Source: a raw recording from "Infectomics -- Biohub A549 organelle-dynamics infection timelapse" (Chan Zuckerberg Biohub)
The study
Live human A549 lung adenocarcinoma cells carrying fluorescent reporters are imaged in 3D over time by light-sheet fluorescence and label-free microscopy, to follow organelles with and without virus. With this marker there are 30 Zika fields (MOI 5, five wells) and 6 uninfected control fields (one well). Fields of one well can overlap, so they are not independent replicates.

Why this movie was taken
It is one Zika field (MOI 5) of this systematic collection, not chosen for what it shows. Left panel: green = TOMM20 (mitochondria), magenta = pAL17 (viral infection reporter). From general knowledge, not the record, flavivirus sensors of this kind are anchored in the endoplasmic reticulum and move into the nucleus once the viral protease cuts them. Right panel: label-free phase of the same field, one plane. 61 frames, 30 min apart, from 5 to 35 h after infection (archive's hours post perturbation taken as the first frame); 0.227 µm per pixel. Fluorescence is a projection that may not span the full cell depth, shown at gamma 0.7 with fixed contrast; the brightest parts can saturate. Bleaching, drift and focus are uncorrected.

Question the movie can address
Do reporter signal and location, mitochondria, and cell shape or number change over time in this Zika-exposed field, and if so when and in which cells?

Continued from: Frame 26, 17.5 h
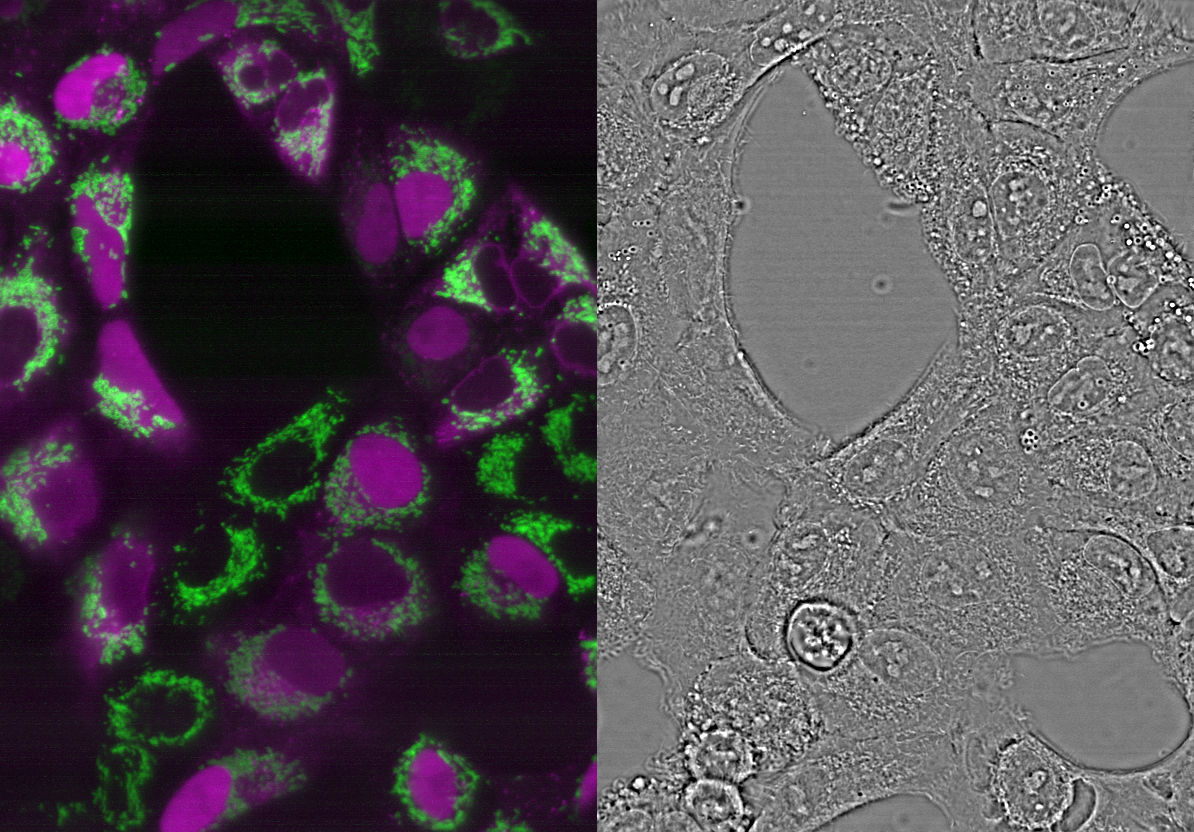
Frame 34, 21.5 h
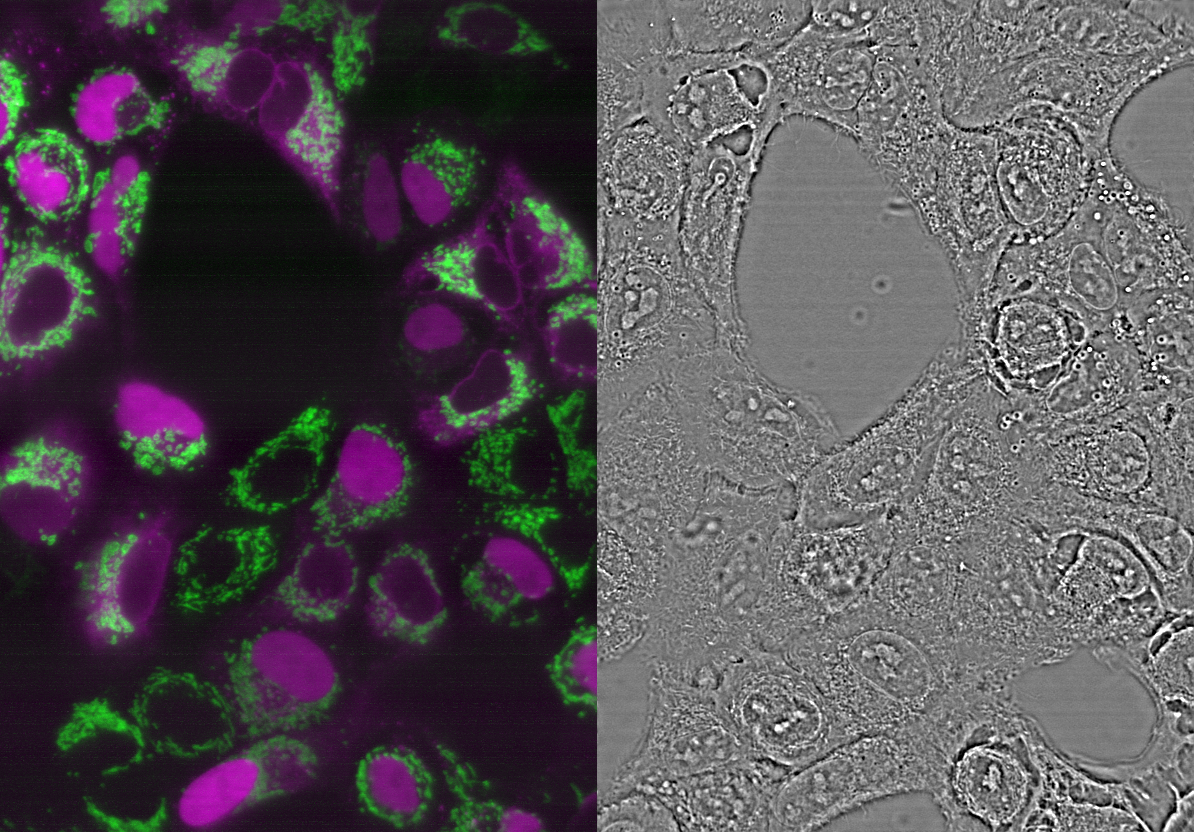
The sister cells beside the open gap become joined, or seem to, hours after dividing. Their pAL17-filled nuclei lie visibly apart until 18.0 h, tapering toward each other; at 18.5 h the upper one reaches the lower, by 20.0 h the link is drawn out to a narrow strand, at 20.5 h only a faint thread remains, and by 21.0 h both nuclei have shortened. A chromatin bridge too thin to see earlier, then stretched and broken, would explain this stretch and recoil. Because no link is visible earlier, overlap of two crowded, deforming nuclei or reporter in narrow cytoplasm is equally open. The lower nucleus then looks brighter, but compaction could account for that. The upper sister keeps its ring-shaped mitochondria.

More cells send reporter to the nucleus. The flat cell below the central pair, whose nucleus was about as bright as its cytoplasm at 17.5 h, is twice as bright by 21.5 h, and the bottom-edge nucleus brightens further.

Mitosis continues: a broad, weakly pAL17-positive cell rounds by 19.5 h with a plate-like band of chromosomes, divides by 20.0 h and forms two weakly labelled nuclei by 21.5 h. The bottom TOMM20-only division also completes.

The dead sphere gives way by 19.5 h to a granular mass over a TOMM20-only cell, through rupture or engulfment. At the left margin, the cell with the bright, indented nucleus stays alive with dense perinuclear mitochondria.

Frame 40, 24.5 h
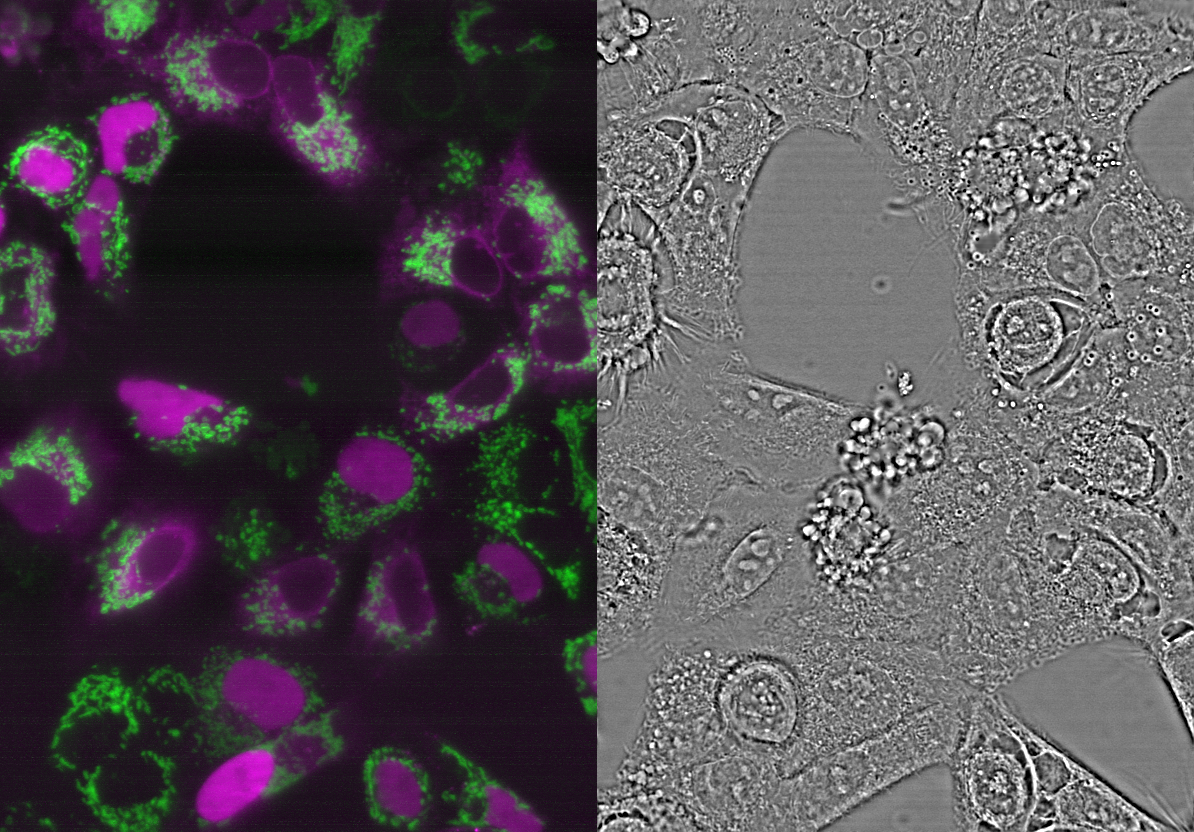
A cluster of deaths now marks this field. Both TOMM20-only cells of the central pair keep branched perinuclear networks until 23.5 h, then by 24.0 h collapse together into masses of blebs, and by 24.5 h only faint TOMM20 clumps remain. In the same half hour, one of the two adjoining cells right of the gap blebs, and by 24.5 h both of their pAL17 nuclei are gone. This fits rapid apoptosis, though leakage or lifting out of the sampled depth may cause the signal loss. The rounder of those two nuclei had filled with reporter between 13 and 17 h and stood almost fourfold above its cytoplasm just before death, so a Zika-driven death is plausible there. The central pair has no readable reporter. Shared lineage, signals between neighbours or light damage could also explain the synchrony.

Among cells still alive, reporter keeps accumulating: the bottom-edge nucleus brightens further, and the nucleus below the central pair passes three times its cytoplasm.

Division persists: a weakly labelled cell at the upper right rounds by 23.0 h, splits by 23.5 h and has two nuclei by 24.5 h. A TOMM20-only cell near the bottom also rounds up by 23.5 h but is still a single round body at 24.5 h, either delayed in mitosis or contracting from stress. At the left margin a cell contracts onto retraction fibres, either entering mitosis or starting to die.

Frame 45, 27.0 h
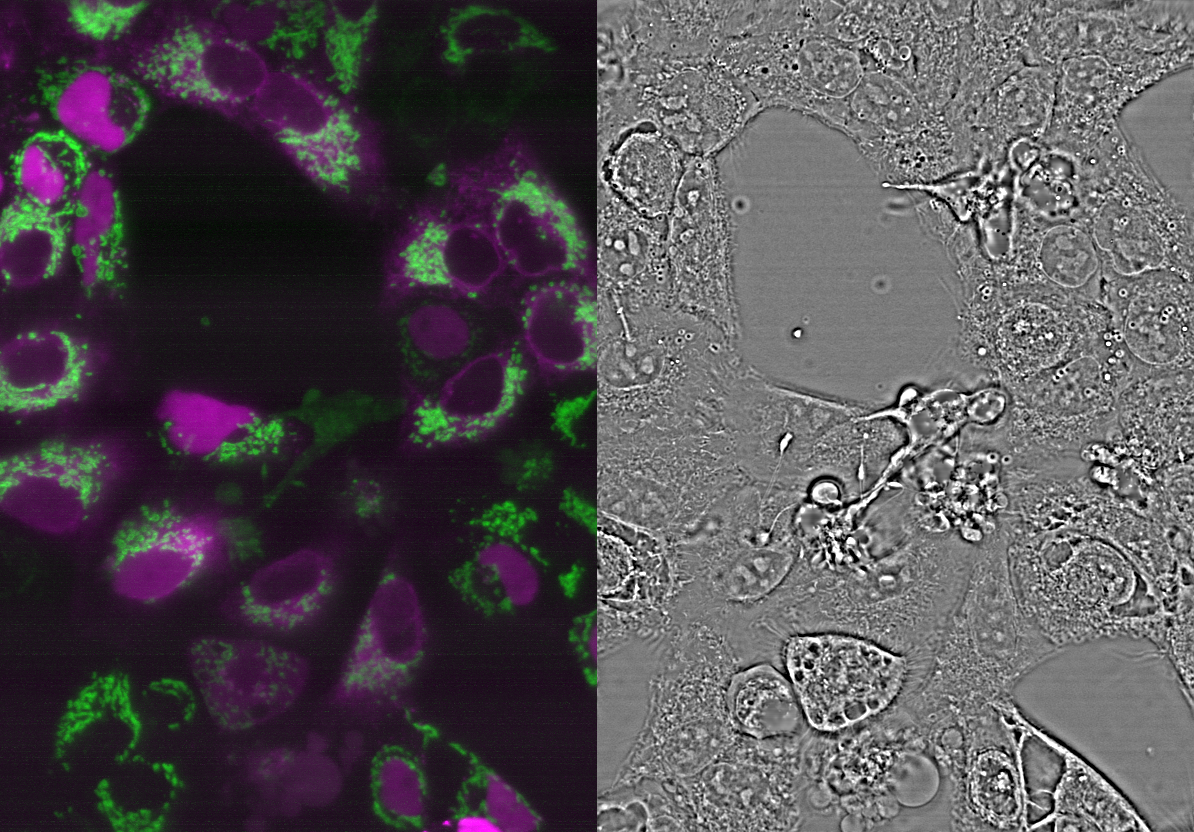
Death spreads through the lower half of the patch and takes cells that had long held pAL17 in their nuclei. The bright-nucleus cell at the bottom shrinks and brightens by 26.0 h, becomes a blebbing mass by 26.5 h, and its reporter then disperses around a large bleb; this last brightening is probably compaction. The neighbour to the right of the dead central pair, strongly nuclear since about 15 h, condenses at 26.5 h and blebs by 27.0 h, roughly 12 h after its reporter moved. A mainly TOMM20-positive cell farther right also blebs. Near the bottom, another cell contracts full of vacuoles, its nuclear pAL17 falling to cytoplasmic level, probably as its nuclear barrier fails, though mitosis is possible. The rounded TOMM20-only cell beside it becomes two-lobed at 25.5 h and then carries a smooth clear bubble, without forming spread daughters.

A late responder appears in the oval cell left of the dead pair. Its reporter outlines a dimmer nucleus at 24.5-25.0 h and fills it by 26.5 h while the cell stays attached and keeps its nucleoli. That fits cleavage starting many hours later than in its neighbours, though a shift of the nucleus in depth could contribute at first.

The contracted left-margin cell was entering mitosis: two daughters are present by 25.0 h and have clear nuclei with little pAL17.

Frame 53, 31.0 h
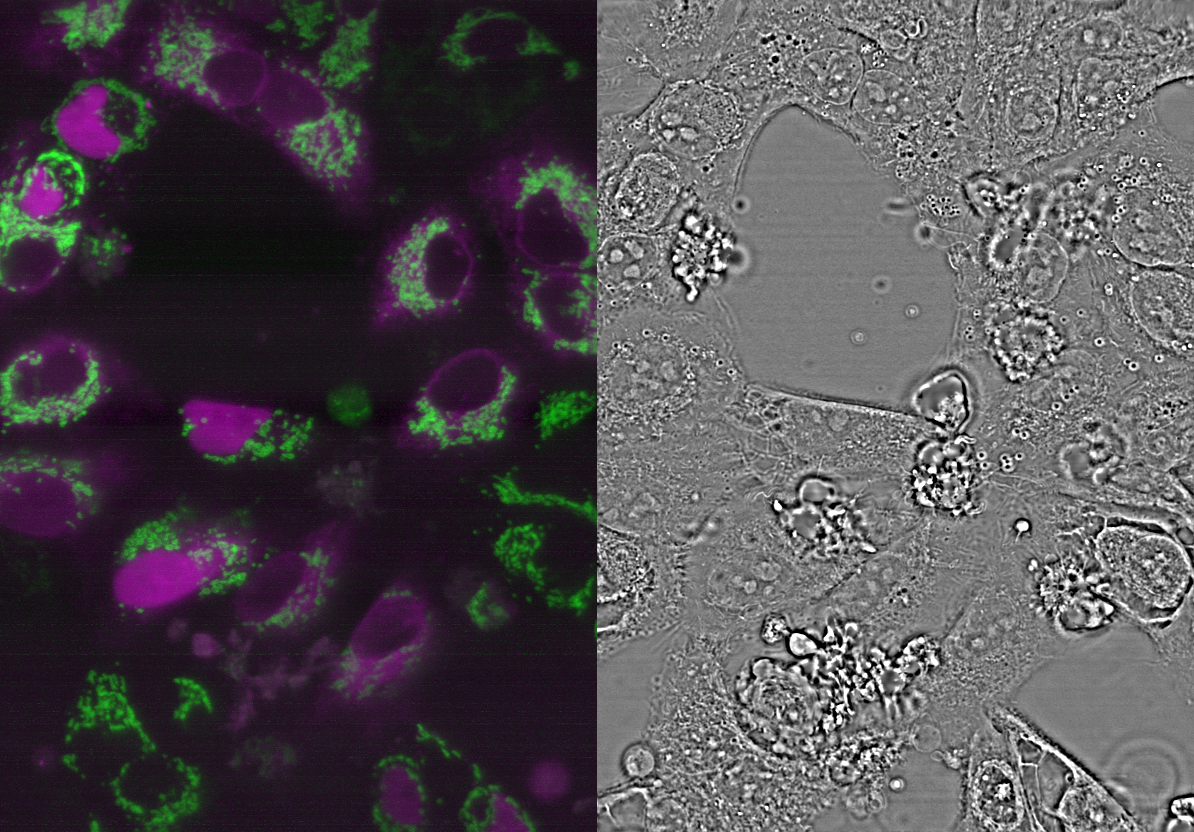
Death now overtakes cells that were dividing or had intact mitochondria shortly before. The vacuole-filled cell near the bottom was in mitosis, settling the earlier doubt: it rounds at 27.5 h and forms two small daughters with pAL17-positive nuclei by 28.5 h. By 30.5 h both daughters have collapsed into blebbing debris, so division does not protect this lineage, whose nucleus had filled with reporter before mitosis. Mitotic damage, infection or light stress could explain it. The rounded TOMM20-only cell beside them also starts to bleb from about 30.0 h and keeps only a patch of mitochondria.

Between 29.5 and 30.5 h, three separate cells also lose their pAL17 nuclei and break up: a flat cell beside the open gap, a dimly labelled one across it and one farther down on that side. In the first and third, the reporter had been mostly nuclear for more than ten hours. The gap-side cell keeps mitochondria, some ring-shaped, at 29.5 h, so its final collapse is fast and probably apoptotic.

The oval cell stays flat while its nuclear pAL17 rises by more than half from 26.5 to 30.5 h and its cytoplasm dims, strengthening the case for cleavage. Several bright nuclei survive, whereas cells that keep pAL17 at the nuclear rim stay intact. Nuclear reporter therefore marks cells at risk but does not time their death.

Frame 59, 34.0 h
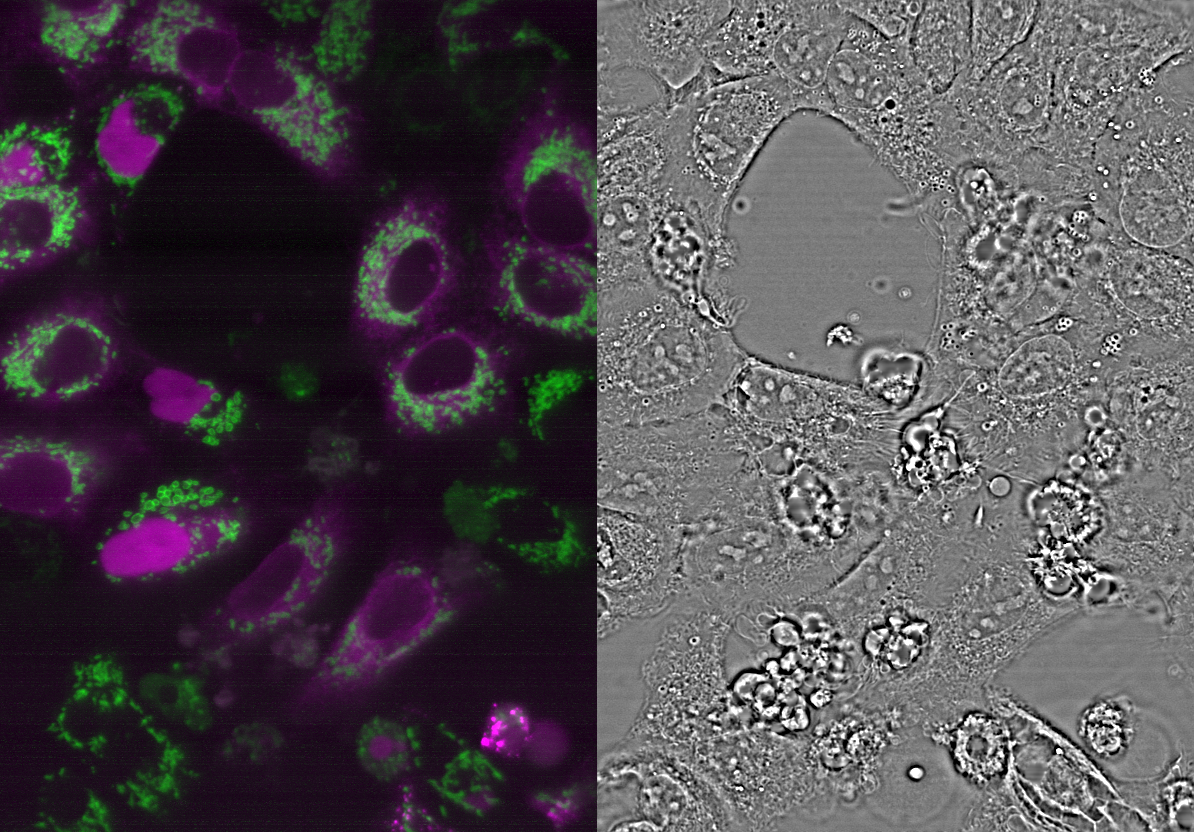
Mitochondria now change visibly in two surviving cells with the strongest nuclear pAL17. In the oval cell, hollow TOMM20 rings become distinct above its nucleus by 34.0 h, while its nuclear reporter keeps rising. The cell on the lower edge of the gap already has small rings at 31.0 h; they cluster on one side and look more open from about 33.0 h, as its nucleus becomes shorter and indented. Since TOMM20 sits on the outer membrane, these rings could be swollen mitochondria or mitochondria curled into loops, both of which stress can produce. Zika is plausible, but ring shapes also existed before 12 h in this field.

Death continues near the lower right. The former spindle-shaped cell, strongly nuclear since about 11 h, pulls back on retraction fibres at 31.5 h, loses its nuclear reporter by 32.0 h and is a granular round body from 32.5 h. Its triangular neighbour loses the nuclear pAL17 over the same hour, with mitochondria spread across the former nuclear area, yet keeps its outline and TOMM20 to 34.0 h; its nuclear barrier has probably failed. Bright pAL17 clumps at 33.0-34.0 h belong to a separate granular body that drifts into the open space beside a detached vesicle, probably apoptotic debris. A TOMM20-only cell at the right margin probably collapses too by 34.0 h, while its neighbour keeps a network. Weakly labelled cells around the gap keep dense perinuclear mitochondria, so the response remains uneven.

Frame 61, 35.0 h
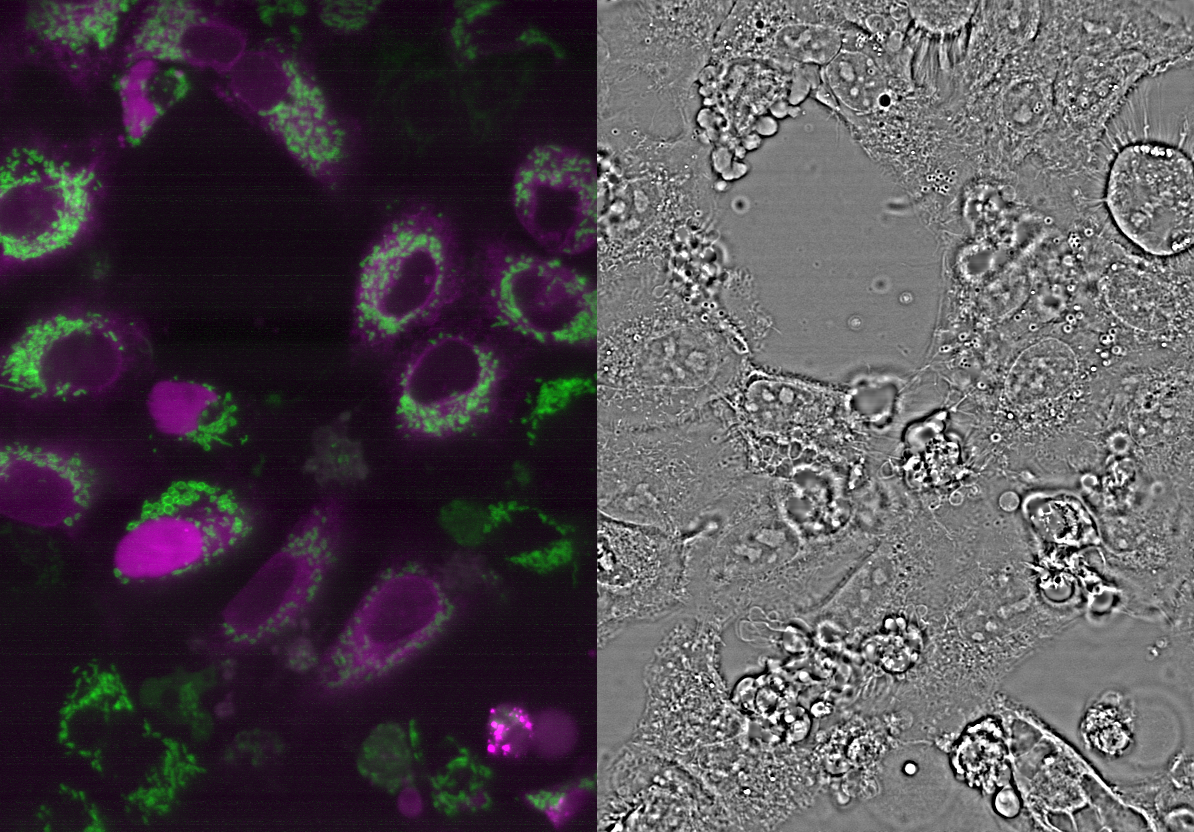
Death reaches two more cells with strongly nuclear pAL17, while others still enter mitosis. The cell at the upper left of the gap, bright-nucleated since it entered the field, is flat at 34.5 h. By 35.0 h it has contracted, blebs cover its free edge and its nucleus is a narrow wedge, consistent with apoptosis. The bright nucleus at the left margin disappears in the same half hour; rough, blebbed material at that edge favours death, though leaving view is possible. In the granular dying cell near the lower right, pAL17 shifts from the centre into a small external bleb by 34.5 h.

At the upper right margin a weakly labelled cell rounds on retraction fibres by 35.0 h, probably entering mitosis, and a cell at the top edge may be doing the same. The oval cell keeps its bright nucleus and TOMM20 rings, whereas the lower gap-side cell's nucleus rounds again, so its indentation was reversible.

By 35 h two populations have separated. Most cells whose reporter moved into the nucleus have died, leaving chiefly the oval cell and the lower gap-side cell, while cells that kept pAL17 at the nuclear rim and in the cytoplasm are intact and some still divide. Protease activity followed by death in infected cells would explain this pattern, but TOMM20-only cells died too, with no readable reporter.

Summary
A549 cells form an adherent sheet that migrates, divides and, later, loses many members. TOMM20 reports mitochondrial outer membranes. pAL17 should enter the nucleus after viral protease cuts its membrane anchor; many nuclei already hold diffuse signal at 5 h, dimmer than the cytoplasm, as in uninfected cells. Until about 9 h cells mainly move and divide: mitochondria scatter at mitosis and regather around daughter nuclei within about an hour. From 9-11 h nuclear pAL17 rises and cytoplasmic signal falls, first in the spindle-shaped and bottom-edge cells, then in cells near the central TOMM20-only pair and right of the gap (13-17 h), below the pair (18-22 h) and finally the oval cell (filled by 26.5 h). The first death begins at 14.0 h with blebbing and shrinkage, probably apoptosis. From 24.0 h deaths cluster, and at least 15 cells have died by 35.0 h. Division persists: at 35.0 h a cell rounds on retraction fibres, probably entering mitosis.

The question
Yes, in part. Nuclear pAL17 rises in at least eight tracked cells, starting between about 9 and 26 h. Most go from at or below their cytoplasm's brightness to two- to fivefold above it, without needing division; two more cells enter the field already bright. A similar ER-anchored reporter moves to the nucleus from about 8 h of dengue infection and not in mock-infected cells (PMC9640912). In two overlapping fields of the single uninfected well, signal fades without such bright nuclei, and blebbing corpses do not accumulate; one field from another Zika well shows both. Zika protease activity is therefore the likeliest cause here, though only one control well exists. Cell survival changes clearly, but divisions and movement prevent a reliable net count. Of the eight risers, all but the oval cell die by 35 h, one through its daughters, about 2 to 21 h after the shift; tracked cells with low nuclear signal survive. TOMM20-only cells also die, but their infection is unreadable. Mitochondria form distinct rings in a few cells and lose organisation in dying ones.

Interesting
Neighbours die almost together. The central TOMM20-only pair is intact at 23.5 h and blebbing by 24.0 h, as another adjoining pair begins to die. Infection, shared lineage or local death signals could explain this; light damage alone is less likely, since the uninfected fields imaged on the same schedule stay healthy. The timing is clear, the cause unknown. Caspase and viral-antigen imaging, lineage tracking and caspase inhibition would test it.

Gap-side sister nuclei lie apart until 18.0 h, join at 18.5 h, draw out to a strand by 20.0 h and recoil by 21.0 h. This may be a chromatin bridge breaking, which could damage DNA. Confidence is low to moderate, since no earlier link is seen and overlap could mimic it. Live DNA and nuclear-envelope labels, then γH2AX staining, would distinguish these.

Ring-shaped mitochondria are present by 7.0 h, pass mainly to one daughter at 13.0 h, and become conspicuous in other cells from about 33 h. The rings are fairly certain; swelling versus looping is not. Matrix and potential dyes with super-resolution or electron microscopy, in infected and uninfected cells, would show their structure and any viral dependence.

